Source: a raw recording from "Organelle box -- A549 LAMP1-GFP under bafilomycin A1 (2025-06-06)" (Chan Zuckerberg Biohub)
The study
Live human A549 lung adenocarcinoma cells, with LAMP1 endogenously tagged with GFP to mark lysosomes, were given bafilomycin A1 (5 or 50 nM), a blocker of lysosomal acidification, or the vehicle DMSO, about 3 or 20 h before imaging. Nine fields were filmed per condition, on a spinning-disk confocal.

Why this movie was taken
It is one field of well 06 (uninfected, 50 nM bafilomycin A1 given 3 h before the first frame), part of a collection comparing dose and treatment time. It was not chosen for what it shows and may be uneventful. Top left: LAMP1-GFP; top right: brightfield, one plane; bottom left: nuclear stain; bottom right: merge, GFP green, nuclei magenta. Only 4 frames, at 3, 4.65, 5.65 and 6.65 h after treatment, so cells can move, divide or detach unseen between them; there is no pre-treatment frame. 0.349 µm per pixel. GFP is a maximum projection that may not span the whole cell depth. Fluorescence is shown at fixed contrast with gamma 0.7, and the brightest parts can saturate; bleaching, drift and focus are not corrected. Fields of one well may overlap and are not independent replicates.

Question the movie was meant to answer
Do the brightness, size, number or position of LAMP1-GFP structures, or the cells themselves, change between 3 and 6.65 h after 50 nM bafilomycin A1, and if so how?

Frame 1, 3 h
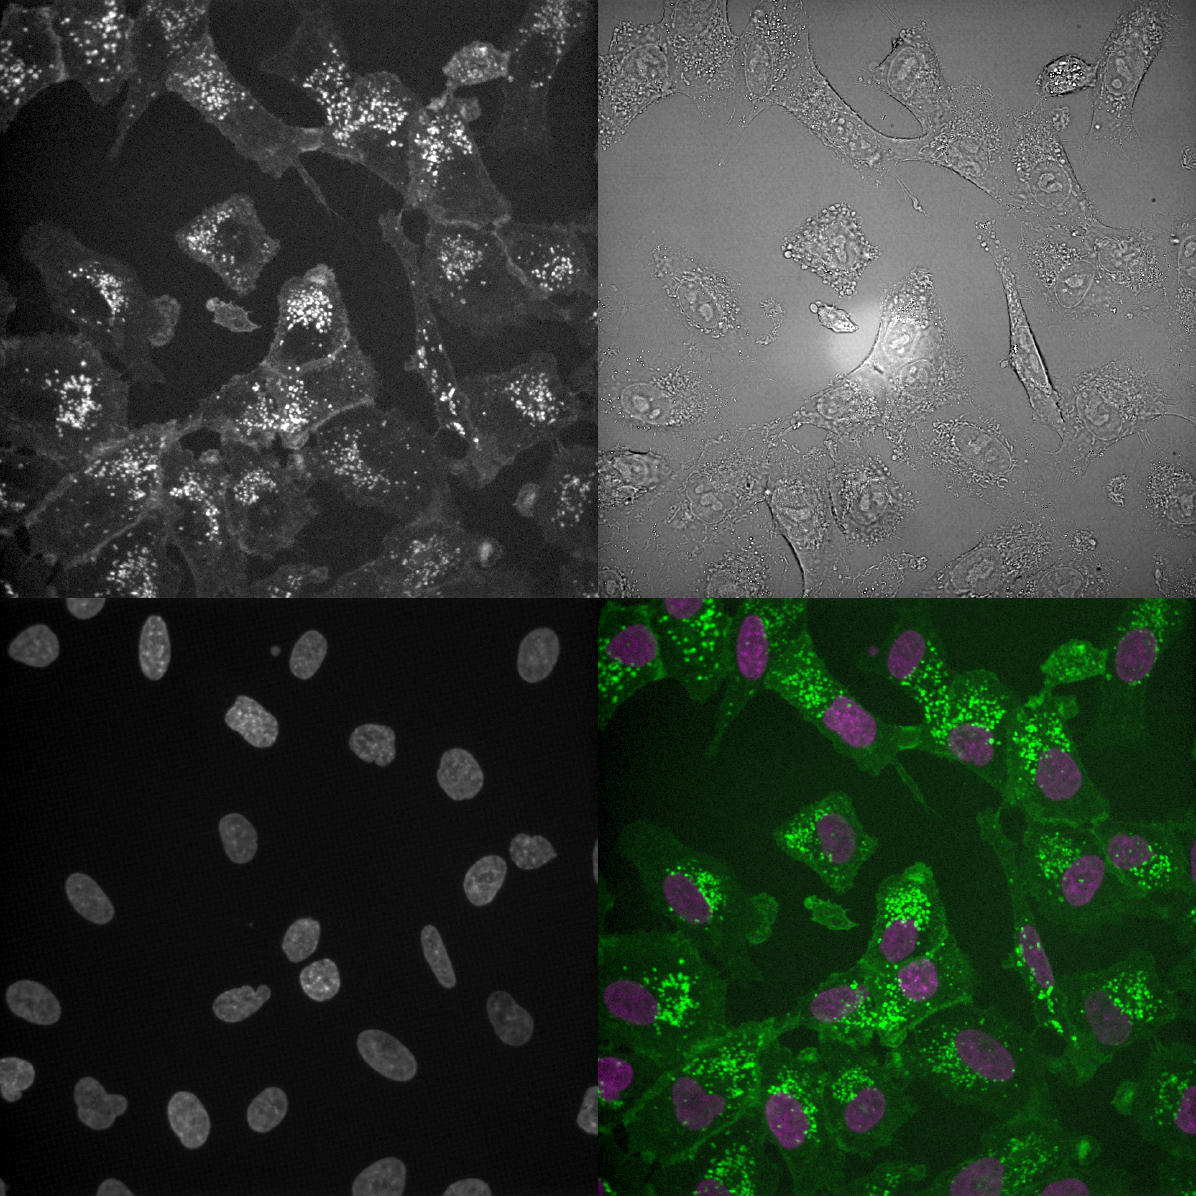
These A549 cells carry GFP on LAMP1, a heavily glycosylated protein of late endosome and lysosome membranes, so the signal reports where that membrane is, not its pH. Normally the V-ATPase pumps protons into these organelles, activating hydrolases that digest endocytosed and autophagic cargo, while dynein and kinesins set their position along microtubules. Bafilomycin A1 blocks the pump. In other cells, the block stalls degradation and autophagic flux, and lysosomes may enlarge, accumulate or shift position; in TZM-bl cells, 48 h at 5 nM raised LAMP1 staining [PMC11435809]. The movie asks whether such changes develop after 3 h.

At 3 h the cells still hold many discrete LAMP1 compartments, mostly gathered beside one face of the nucleus, probably around the microtubule-organising centre, with scattered ones toward the periphery. In the slender spindle-shaped cell they line up along its long axis. Fainter LAMP1 outlines cell edges and contacts, suggesting a plasma-membrane pool, which LAMP1 normally visits in transit. Most cells remain spread, with granular cytoplasm and intact interphase nuclei, some lobed; I see no mitotic figures. The isolated cell above the central group is already studded with small rounded blebs along its whole margin, and a few others bleb locally, so cortical blebbing predates the first frame. Two small, refractile, LAMP1-positive bodies and several flatter patches lack a nucleus and are probably cell fragments or detached protrusions. Without a pre-treatment frame, none of these features can be attributed to the drug.

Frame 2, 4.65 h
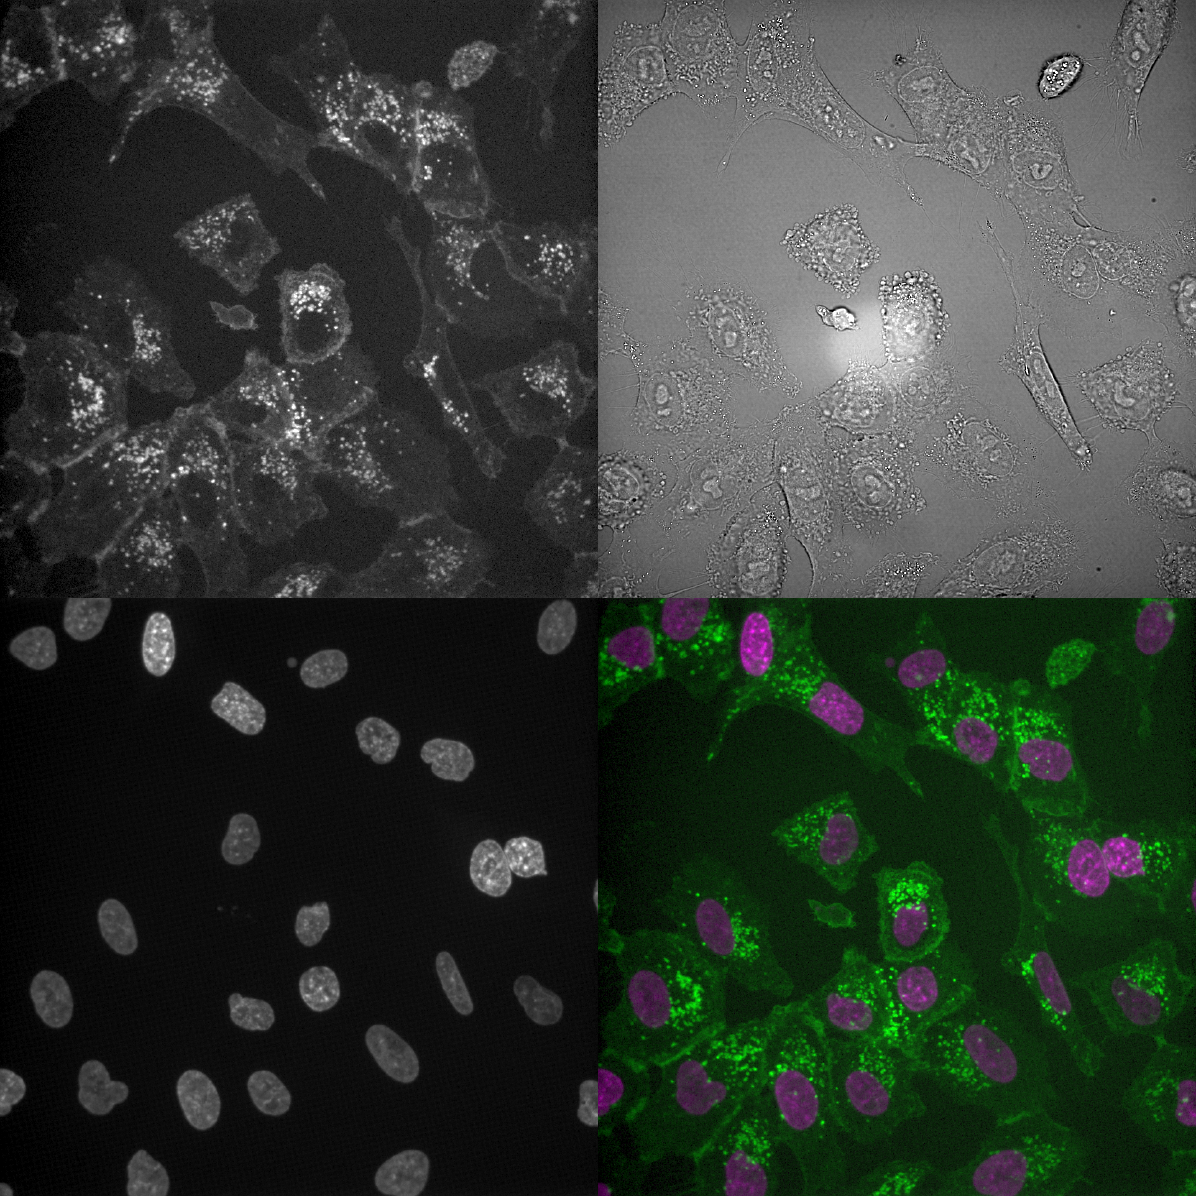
The A549 cells keep migrating and reshaping, their nuclei moving at a median of about 3-4 µm/h, while their lysosomes remain discrete and largely juxtanuclear, so pump blockade has not visibly collapsed or dispersed the compartment. The LAMP1 puncta lose roughly a quarter to a third of their brightness with almost no change in width, so they are dimmer without clear shrinkage or swelling. That could mean less LAMP1 per organelle, but bleaching or a focal shift could do the same. In the spindle-shaped cell, LAMP1 compartments regroup into clusters beside the nucleus, suggesting that microtubule-based transport still works, although the cell's own reshaping could carry them.

The clearest cell change is in the central cell, which withdraws its tapered tip and the sheet reaching its lower neighbour and becomes a compact block ringed with blebs; its footprint changes little and its nucleus stays intact. This probably reflects raised cortical tension and weakened adhesion, through stress or ordinary motility. The isolated cell above stays blebbed and the kidney-shaped cell at the right gains a similar beaded margin, so this is a shared behaviour. Elsewhere two neighbouring nuclei now touch. Nearly every nucleus stains slightly more strongly and a few about twice as much, perhaps from continued dye uptake. I see no mitotic figure. The two refractile bodies lacking nuclei persist, the central one holding faint specks of nuclear stain, while several flatter LAMP1-positive patches have gone, probably drifted off or retracted.

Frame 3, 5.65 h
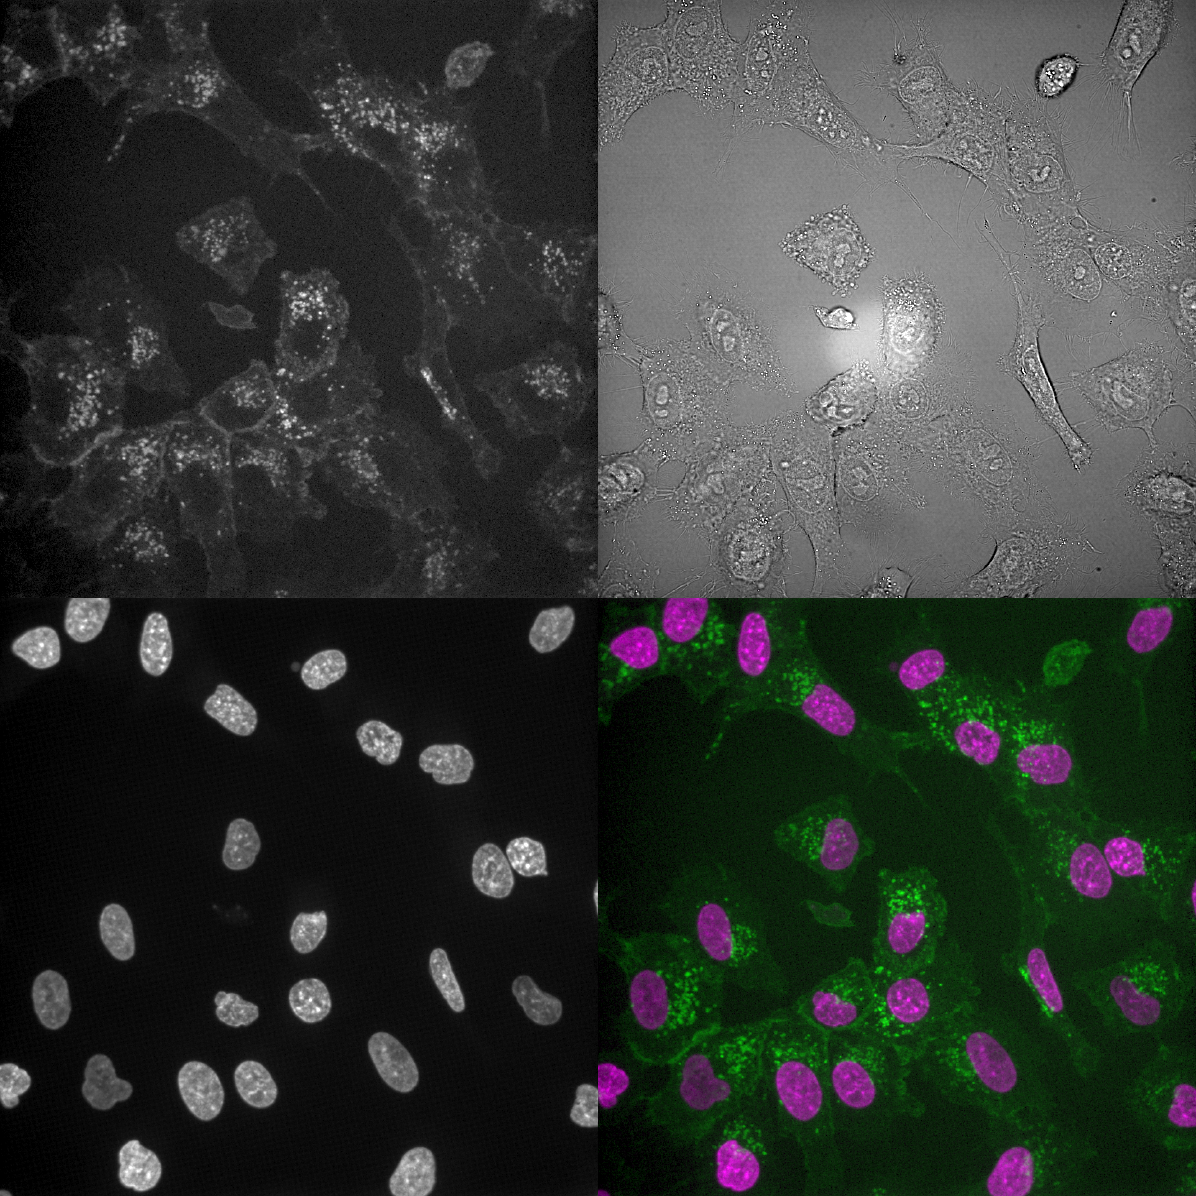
The A549 cells exchange blebs for fine fibres and slow down, without a visible wave of death. Across most of the field, rounded blebs and ragged margins give way to smoother edges fringed with thin filopodia or retraction fibres, and nuclei now move only about 2 µm/h. A settled, reattached cortex would give this picture, though the single brightfield plane may also lie closer to the substrate. The isolated cell keeps its beaded margin in the same plane, so focus alone does not explain the loss elsewhere. The central cell has lost most of its blebs and extends down again, so its blebbing was at least partly reversible, which argues against committed death. Its neighbour just below has drawn into a compact, sharply bounded body; its nucleus is more wrinkled and slightly smaller (about 167 to 153 µm²) but not fragmented. Contractile pull on the nucleus could explain this, though stress remains possible.

LAMP1 compartments stay discrete and juxtanuclear, with no obvious swelling or dispersal. In the spindle-shaped cell they form a bright file alongside the nucleus, so they are still being repositioned, probably along microtubules. LAMP1 puncta have dimmed to about half their 3 h brightness, and cell-edge membrane and the nucleus-free bodies have dimmed too. This favours bleaching or a focus change over loss from lysosomes alone. Median nuclear stain about doubles in this hour, probably from continued dye uptake; the touching pair has slightly separated, and I see no mitotic figure.

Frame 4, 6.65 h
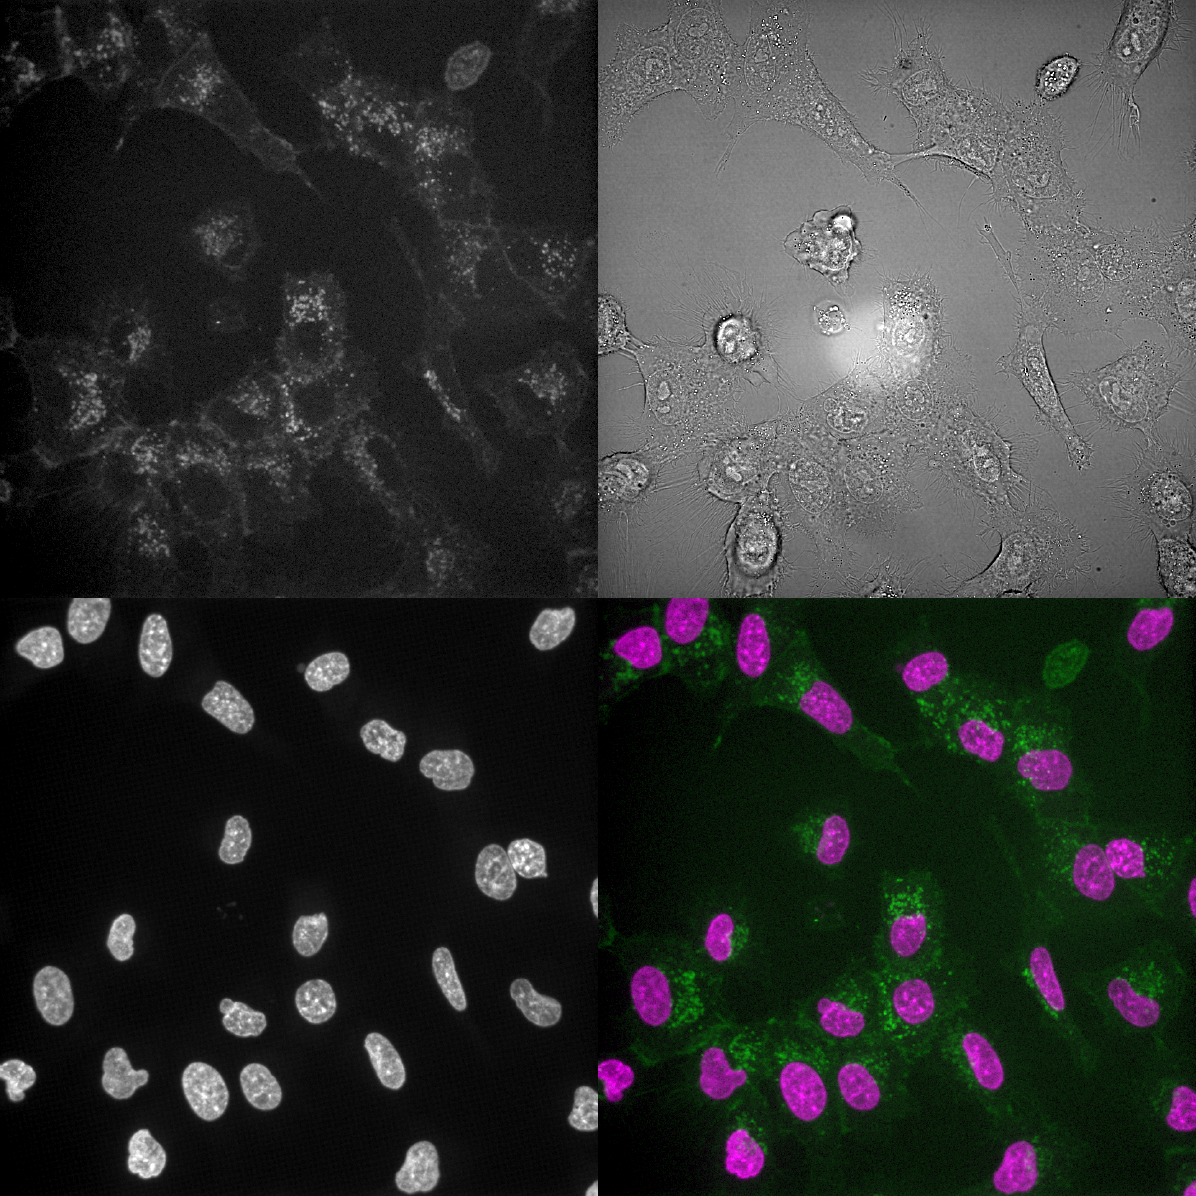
Several A549 cells retract over this hour, probably as actomyosin contraction outweighs adhesion, while most nuclei barely move (about 1.5 µm/h). The cell left of the central group rounds up, leaving fine retraction fibres, and its nucleus shrinks by about a quarter (208 to 151 µm²) and indents. Its uncondensed, interphase-like chromatin argues against mitotic rounding. The oval cell at the lower right of the central group also draws in on trailing fibres, its nucleus falling from about 262 to 203 µm². The isolated cell trades its small beads for broad lobes and one large bleb around a narrower nucleus; early death or reversible cortical blebbing could explain this, but none of these nuclei has fragmented. A cell near the bottom also compacts, whereas the one that had contracted by 5.65 h has respread and its nucleus has partly re-expanded, so contraction is not always terminal. The central nucleus-free body swells into a pale round ghost and loses most of its LAMP1 signal, perhaps through membrane breakdown.

Lysosomes remain discrete and mostly juxtanuclear, without obvious swelling, and become crowded beside the nucleus in the rounding and lobed cells. LAMP1 dims again at both puncta and cell edges, consistent with bleaching or focus change. Overall, changing cell shape is clearer than lysosomal remodelling; this field alone cannot assign either to bafilomycin.

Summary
LAMP1-GFP marks late endosome and lysosome membranes, whatever their pH. The V-ATPase acidifies these organelles for digestion, while microtubule motors set their position; bafilomycin blocks the pump. At 3 h, the A549 cells already hold many discrete LAMP1 compartments, mostly beside the nucleus. This arrangement persists to 6.65 h without obvious swelling or dispersal. Compartments regroup in the spindle-shaped cell at 4.65 h and form a file along its nucleus by 5.65 h, so transport probably continues.

LAMP1 signal falls throughout, at puncta and fainter membrane, while nuclear stain rises about 2.6-fold. Cell behaviour changes more distinctly. Nuclear movement slows from about 3-4 to 1.5 µm/h, and blebbed margins mostly give way to fringes of fine fibres by 5.65 h. The central cell is ringed with blebs at 4.65 h and smooths by 5.65 h, when its lower neighbour contracts; that neighbour has respread by 6.65 h. By then, the cell left of the central group has rounded, an oval cell has drawn in, and the isolated cell, beaded from the start, has formed a large bleb. No mitotic figure or fragmented nucleus appears in the sampled frames.

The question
The movie answers partly. Punctum brightness falls to about a third between 3 and 6.65 h, and fainter cell membrane to about 60%. One vehicle field filmed the same way falls by nearly the same fractions, so bleaching or focus explains this better than bafilomycin. The rise in LAMP1 staining reported after 48 h in TZM-bl cells [PMC11435809] is not seen here. Punctum width at half height barely changes, so there is no measurable swelling or shrinkage at this resolution. Number cannot be judged, because faint compartments drop below detection. Position stays mainly juxtanuclear; detected puncta lie slightly nearer the nucleus at the end (median 4.3 to 3.2 µm), as in vehicle (5.2 to 4.2 µm), and they crowd in cells that retract by 6.65 h. Cell slowing, fringe fibres, rounding and rising nuclear stain also occur in the 3 h vehicle field, and cells of a 20 h vehicle field round and bleb en masse. These changes are therefore not specific to bafilomycin; light, dye or culture stress are candidates. With one vehicle field at this time, a modest drug effect remains possible, and any response completed before 3 h is invisible.

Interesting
First, contraction and blebbing affect single cells at different times. The lower neighbour clearly recovers within an hour, its nucleus shrinking and re-expanding with it (167, 153, 171 µm²), and the central cell loses its blebs. Individual cells may pass through bouts of high actomyosin tension, from stress, illumination or ordinary motility; the cause is unknown. Imaging every few minutes with a myosin reporter, ROCK inhibition, and unstained and low-light controls would test this.

Second, LAMP1 clusters often sit against a flattened or concave nuclear face, as in the central cell, the kidney-shaped nucleus at the right and the rounded cell at 6.65 h. Centrosome-linked forces may shape the nucleus and gather lysosomes together. I am moderately sure of the association; centrosome labelling and nocodazole would test the mechanism.

Third, two nucleus-free bodies persist for hours, but by 6.65 h the central one, which holds faint specks of nuclear stain, has swollen into a pale sphere and nearly lost LAMP1, while the upper one keeps about half of its signal. They may be cell fragments differing in membrane integrity. Confidence is low with two examples; membrane-impermeant dye and actin imaging would help.

